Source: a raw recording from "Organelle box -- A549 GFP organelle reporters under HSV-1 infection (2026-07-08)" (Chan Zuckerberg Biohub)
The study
Live A549 human lung adenocarcinoma cells, each well carrying one GFP organelle marker, are left uninfected or given mCherry-tagged herpes simplex virus 1 at MOI 3 and imaged on a spinning-disk confocal every 3 h. With this marker there are 18 uninfected fields (wells A3, D3) and 32 infected fields (wells B3, C3).

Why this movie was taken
It is one field of the uninfected control, well D3, for comparison with infected wells. Top left: GFP-tagged TOMM70, marking the mitochondrial outer membrane, as a maximum projection that may not span the whole cell depth. Top right: label-free phase, one plane. Bottom left: the virus's mCherry channel, one plane; no virus was added here. Bottom right: Hoechst (DNA), one plane. Seven frames, at 0, 3, 6, 9, 12, 15 and 18 h after virus was added to the infected wells; 0.351 µm per pixel. Cells can move, divide or detach unseen between frames. Fluorescence is shown with gamma 0.7 and fixed contrast, and the brightest parts can saturate; bleaching, drift and focus are uncorrected. Nobody chose this field for what it shows. Fields of one well may overlap and are not independent replicates.

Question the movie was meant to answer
Without virus, what do the mitochondria, nuclei and cell shapes look like over 18 h, and what, if anything, changes?

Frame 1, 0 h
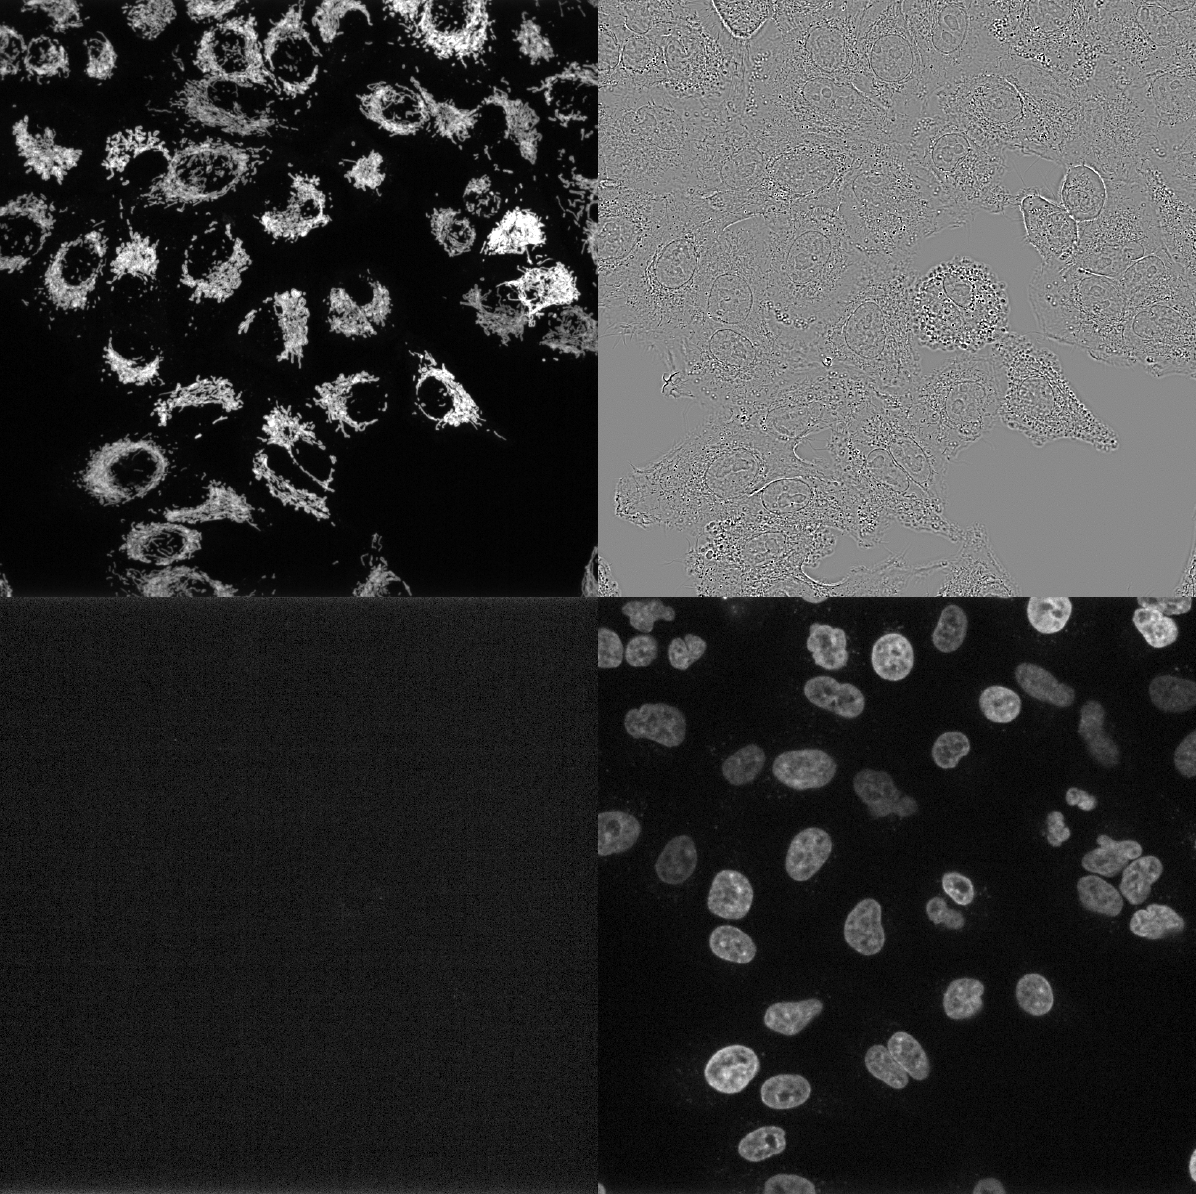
These A549 cells, derived from alveolar-type lung epithelium, are a growing, motile population, and this field sets the baseline against which infected wells will be judged. TOMM70 is a receptor that brings chaperone-bound precursor proteins to the import pore of the mitochondrial outer membrane, so its GFP tag outlines each mitochondrion. In healthy cells, fusion, fission and transport along microtubules continually reshape this network. HSV-1 is known from other work to alter mitochondria and rearrange chromatin; here the question is how much the cells change without it.

The cells now look largely healthy. They form a spread, flat sheet with cell-free space over about a fifth of the field, room to migrate and divide into. Mitochondria are mostly short tubules and threads, packed around the nucleus as rings or one-sided caps, thinning toward the periphery. TOMM70 signal varies between cells, probably through different reporter expression or cell thickness. Most nuclei are oval, with textured chromatin and dark nucleolar regions, though several are lobed or indented. Two adjoining rounded cells with small, already bilobed nuclei are probably recent daughters, but stressed cells could look similar. One rounded mound crowded with granules, perhaps lipid droplets or vacuoles, holds two nuclei of unequal brightness, so it is either a binucleate cell or two cells heaped together. The mCherry channel shows only background, as expected without virus.

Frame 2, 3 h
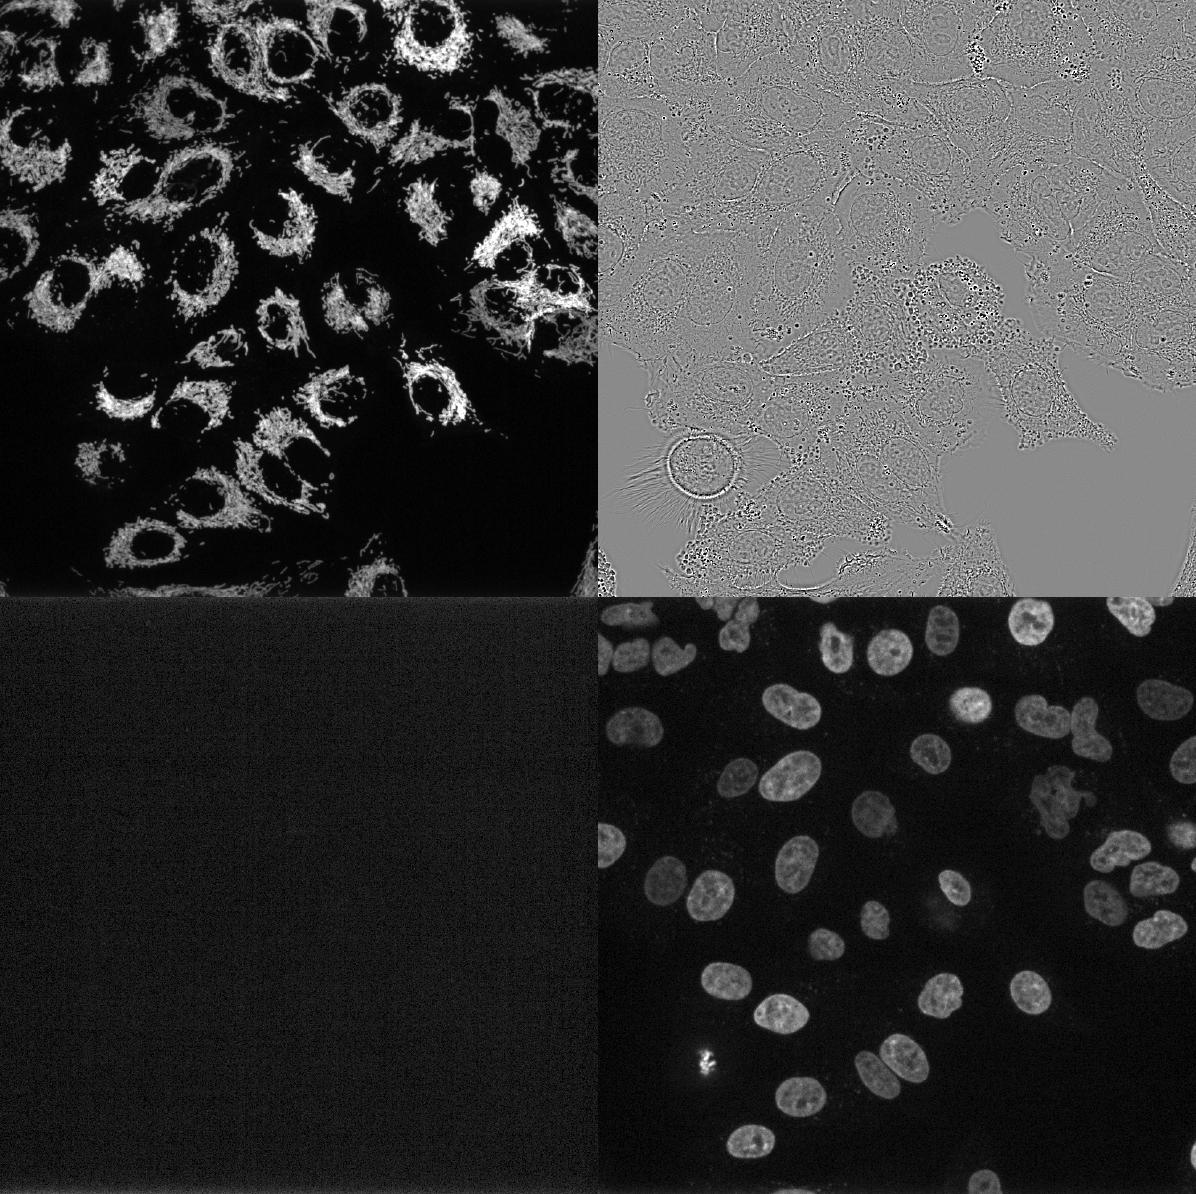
The uninfected population is cycling, and one large cell at the sheet's edge has entered mitosis. It has rounded up on a fringe of retraction fibres, which keep a rounded cell anchored to its old footprint, and its oval nucleus is now a compact, irregular cluster of chromosomes, most likely prometaphase. Its broad TOMM70 ring has become a small, dim patch of short mitochondria; mitotic fission may contribute, but a taller cell may also extend beyond the projected depth.

Near the centre, one nucleus has apparently been replaced by two smaller ones, each with its own mitochondria, so a division was probably completed unseen. The paired rounded cells have flattened, supporting recent daughters over dying cells. Their small nuclei have swelled into one continuous-looking lobed mass between two mitochondrial clusters. Part of a cell border already runs between the clusters in phase, which favours two lobed sister nuclei pressed together, though failed cytokinesis is not yet excluded.

Elsewhere, mitochondria remain threadlike and perinuclear while the cells spread, and the cell-free space has fallen from about 20% to 16% of the field. Rounding and mitochondrial dimming therefore occur without virus.

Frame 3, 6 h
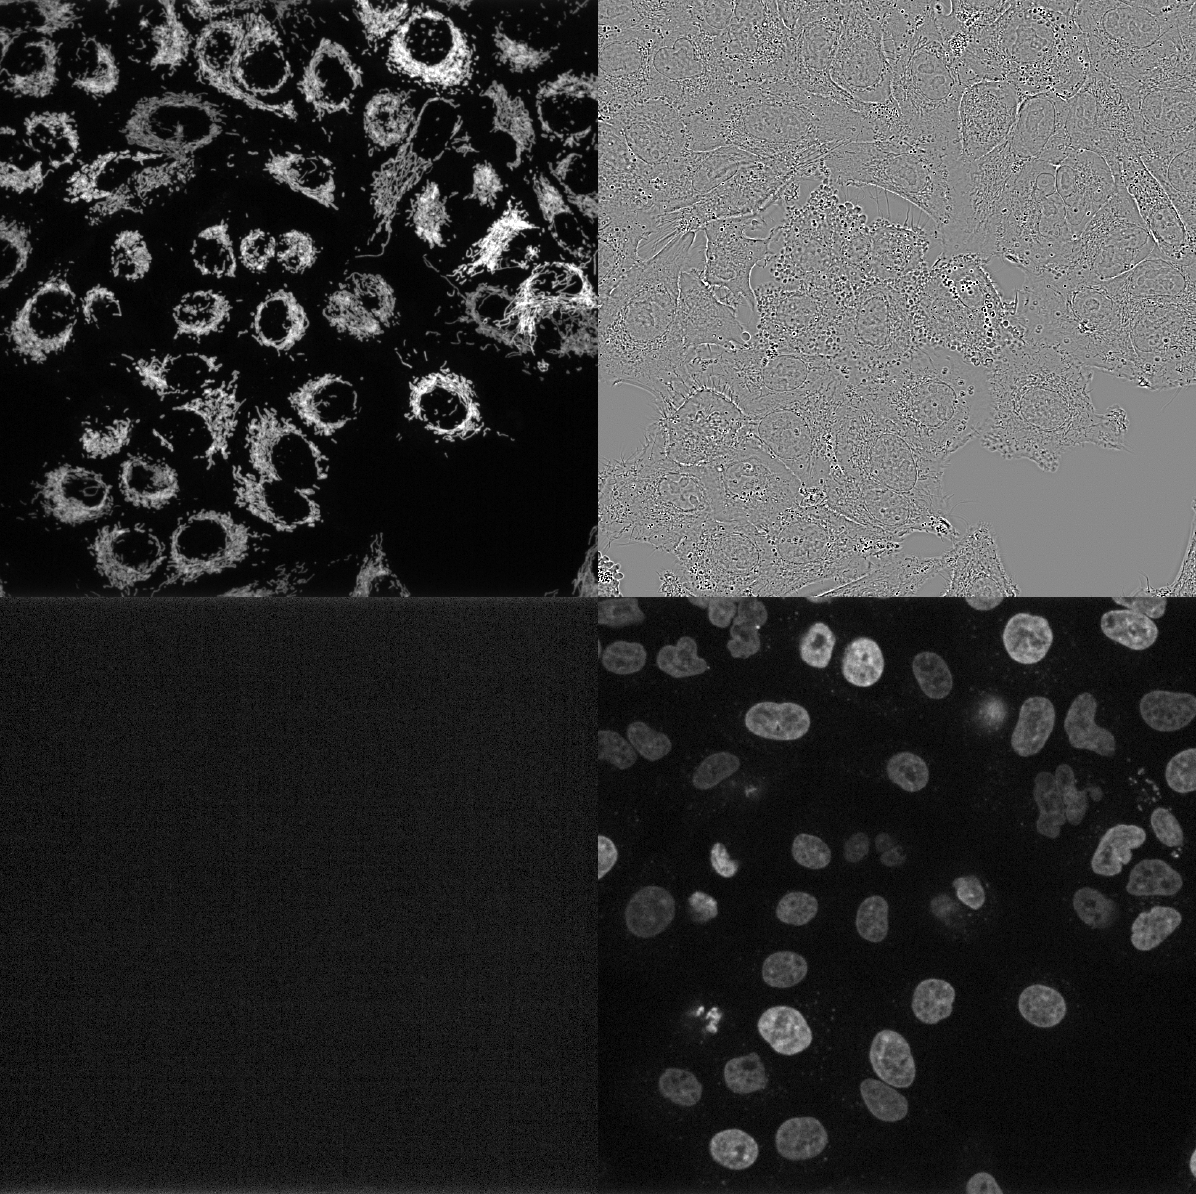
The uninfected sheet keeps dividing. Two similar small nuclei, each ringed by its own mitochondria, now sit beside the earlier mitotic cell's site, so it probably completed division and restored the perinuclear network. Just above, a cell that probably had an intact nucleus at 3 h now contains condensed chromatin in two unequal pieces and a compact mitochondrial patch, with retraction fibres in phase. Mitosis is likely, but the cell is not fully rounded and the stage is unclear; faulty segregation, death, or the first cell still arrested are also possible. Farther into the sheet, a bright oval nucleus has given way to a small, blurred chromatin bar with a dim, compact TOMM70 patch, probably a mitotic plate lying out of the focal plane.

In the centre, several larger cells appear to have given way to pairs with small nuclei and compact mitochondria, probably daughters, though links across 3 h are uncertain. Around them cells have contracted, opening slits crossed by fibres, even as total cell-free space shrinks.

One elongated cell has drawn its mitochondria into long, branching threads, probably along microtubules as it stretched. A cell border now separates the lobed nuclear mass into two groups, each with its own mitochondrial cluster, so these are two neighbouring cells, probably sisters that both rebuilt misshapen nuclei after mitosis. Nuclear distortion therefore needs no virus; mCherry remains at background.

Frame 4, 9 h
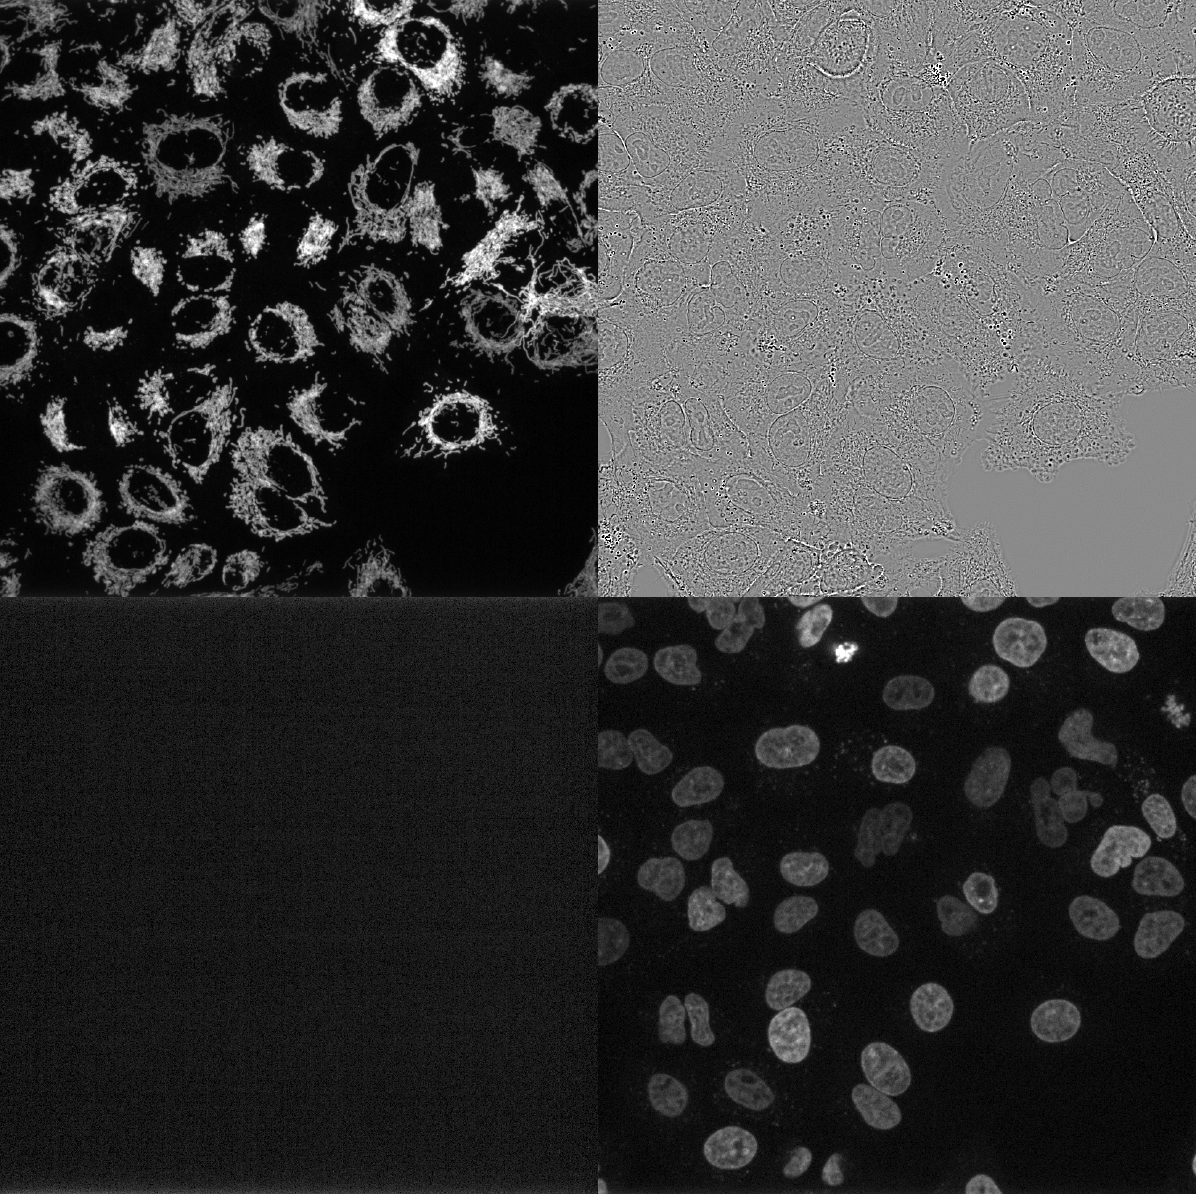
The dividing cells are completing mitosis and rebuilding interphase nuclei. Where one cell held clumped chromatin at 6 h, two smooth, elongated nuclei now lie side by side, each with a mitochondrial crescent on its outer flank, which favours a completed mitosis over death. Two young pairs near the sheet's middle share this layout, with nuclei facing inward and larger than at 6 h. Probably the mitochondria gather along microtubules near the centrosome, which sits at the old spindle pole, while the chromatin decondenses and imported protein swells the nuclei. Below the site of the blurred chromatin bar, two new nuclei with fine mitochondrial threads are probably its daughters.

Division continues elsewhere: two more cells have rounded and condensed their chromosomes, while near the lower edge one large nucleus has apparently given way to two small ones, suggesting a whole mitosis between frames.

The granule-rich central cells have flattened and the slits between them have closed, leaving about 9% of the field cell-free. The mound that held two nuclei now shows a mitochondrial network around each. The stretched cell has drawn its mitochondrial threads back around its nucleus, so that shape was transient. The adjoining sisters keep their lobed nuclei, one with a small satellite lobe, on either side of a clear cell border. mCherry remains at background.

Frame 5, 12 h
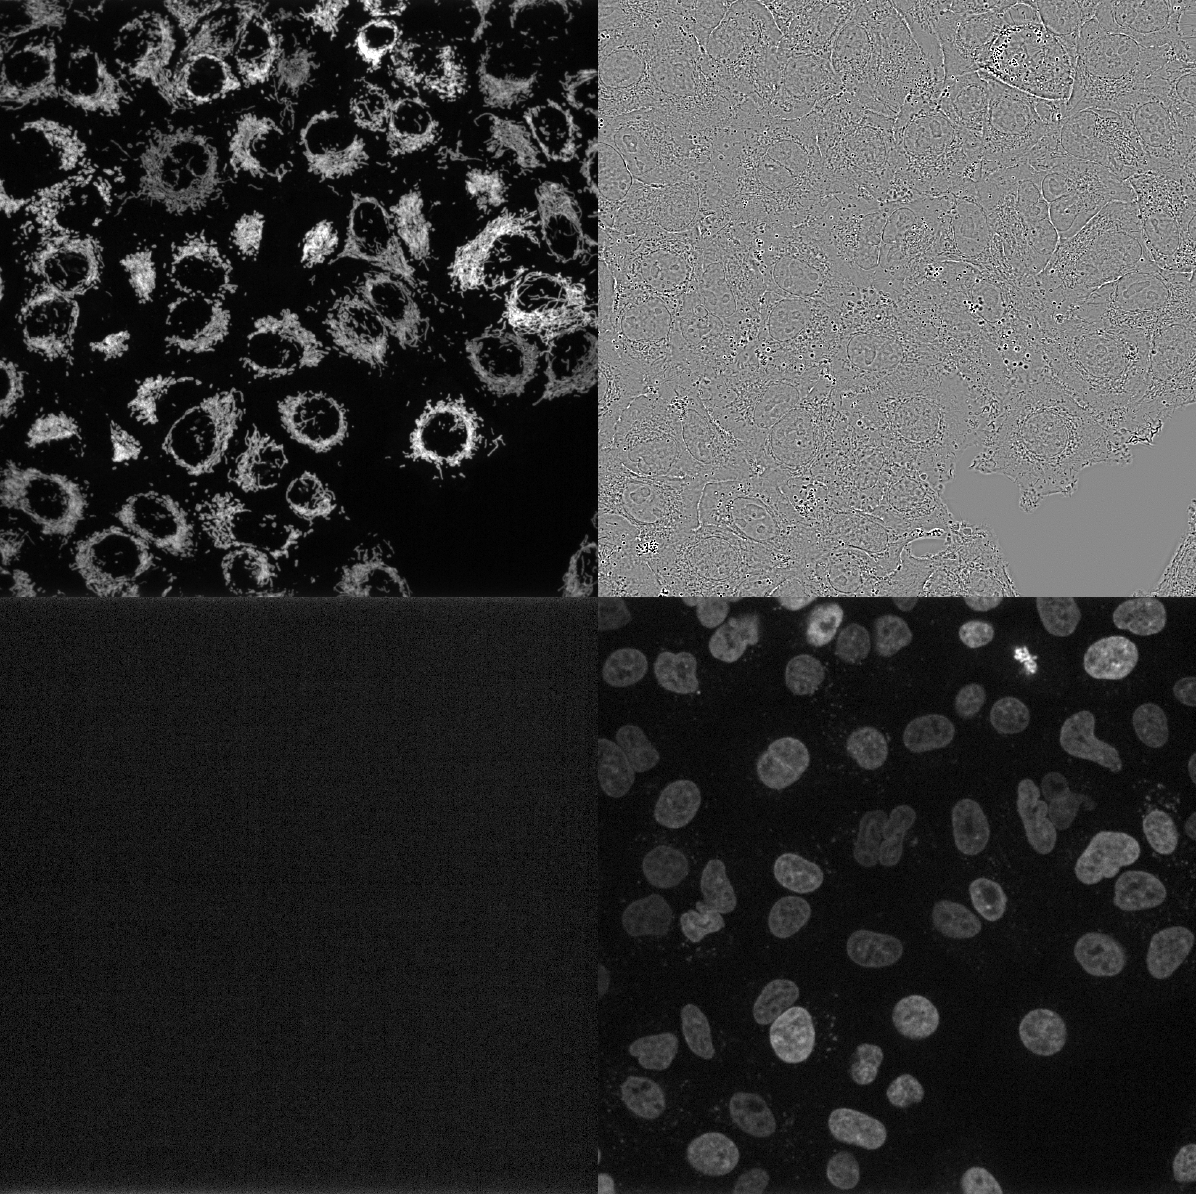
The uninfected cells keep cycling, and mitochondrial remodelling follows each division. Near the lower centre, one of two neighbouring large nuclei has apparently given way to two small ones, each with its own mitochondrial network, so mitosis probably began and finished between frames. Above the centre, another pair has probably replaced a single nucleus. Both cells with condensed chromosomes at 9 h are gone, and two ordinary nuclei lie near each site, consistent with successful divisions. Elsewhere along the upper edge, a cell with a bright TOMM70 ring has rounded and condensed its chromosomes, and its mitochondria are now shorter and scattered, so mitotic fragmentation again occurs without virus.

The daughters from 9 h have moved apart and turned, keeping their mitochondrial caps, so one-sided clustering outlasts division. A cell near the right edge has gathered its long threads around its nucleus. The sheet is still spreading: broad, ruffled edges have narrowed the cell-free space to about 7% of the field. The adjoining sisters with lobed nuclei persist as two cells, and mCherry stays at background.

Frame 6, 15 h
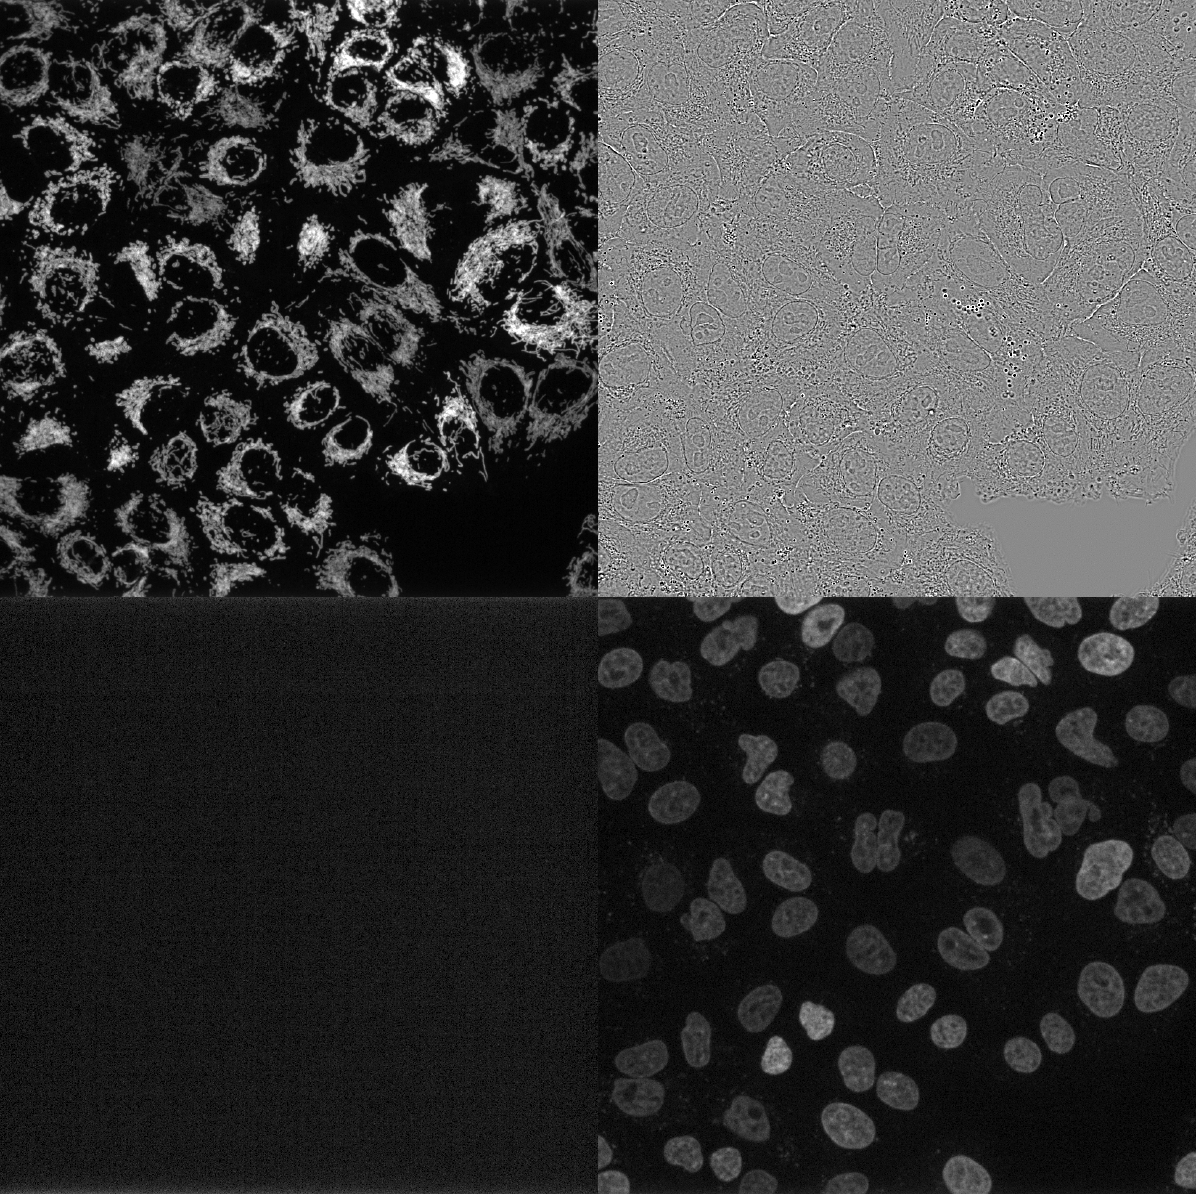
This interval has the most apparent divisions so far. The mitotic cell near the upper edge has probably finished: two nuclei press together where its condensed chromosomes lay, with bright mitochondria on their outer flanks. Elsewhere, about five large nuclei have apparently given way to smaller pairs, so whole mitoses probably fitted between frames. With so few events, chance could explain the rise. No condensed chromosomes are visible now. The daughters have already rebuilt threadlike mitochondrial rings and caps, so any mitotic reshaping was reversed within hours.

TOMM70 level may pass through division: the brightly ringed cell at the sheet's edge left two fairly bright daughters, while a dim, broad cell left two dim ones with bent nuclei. Other mothers of middling or high brightness left dim daughters, so this hints at stable differences in reporter expression without excluding cell shape or thickness.

The sheet has advanced into the gap, now about 5% of the field and bordered by a continuous cell edge, and the cells behind it have moved their nuclei and mitochondria forward together, consistent with active spreading. The adjoining sisters keep their lobed nuclei without dividing again; mCherry remains at background.

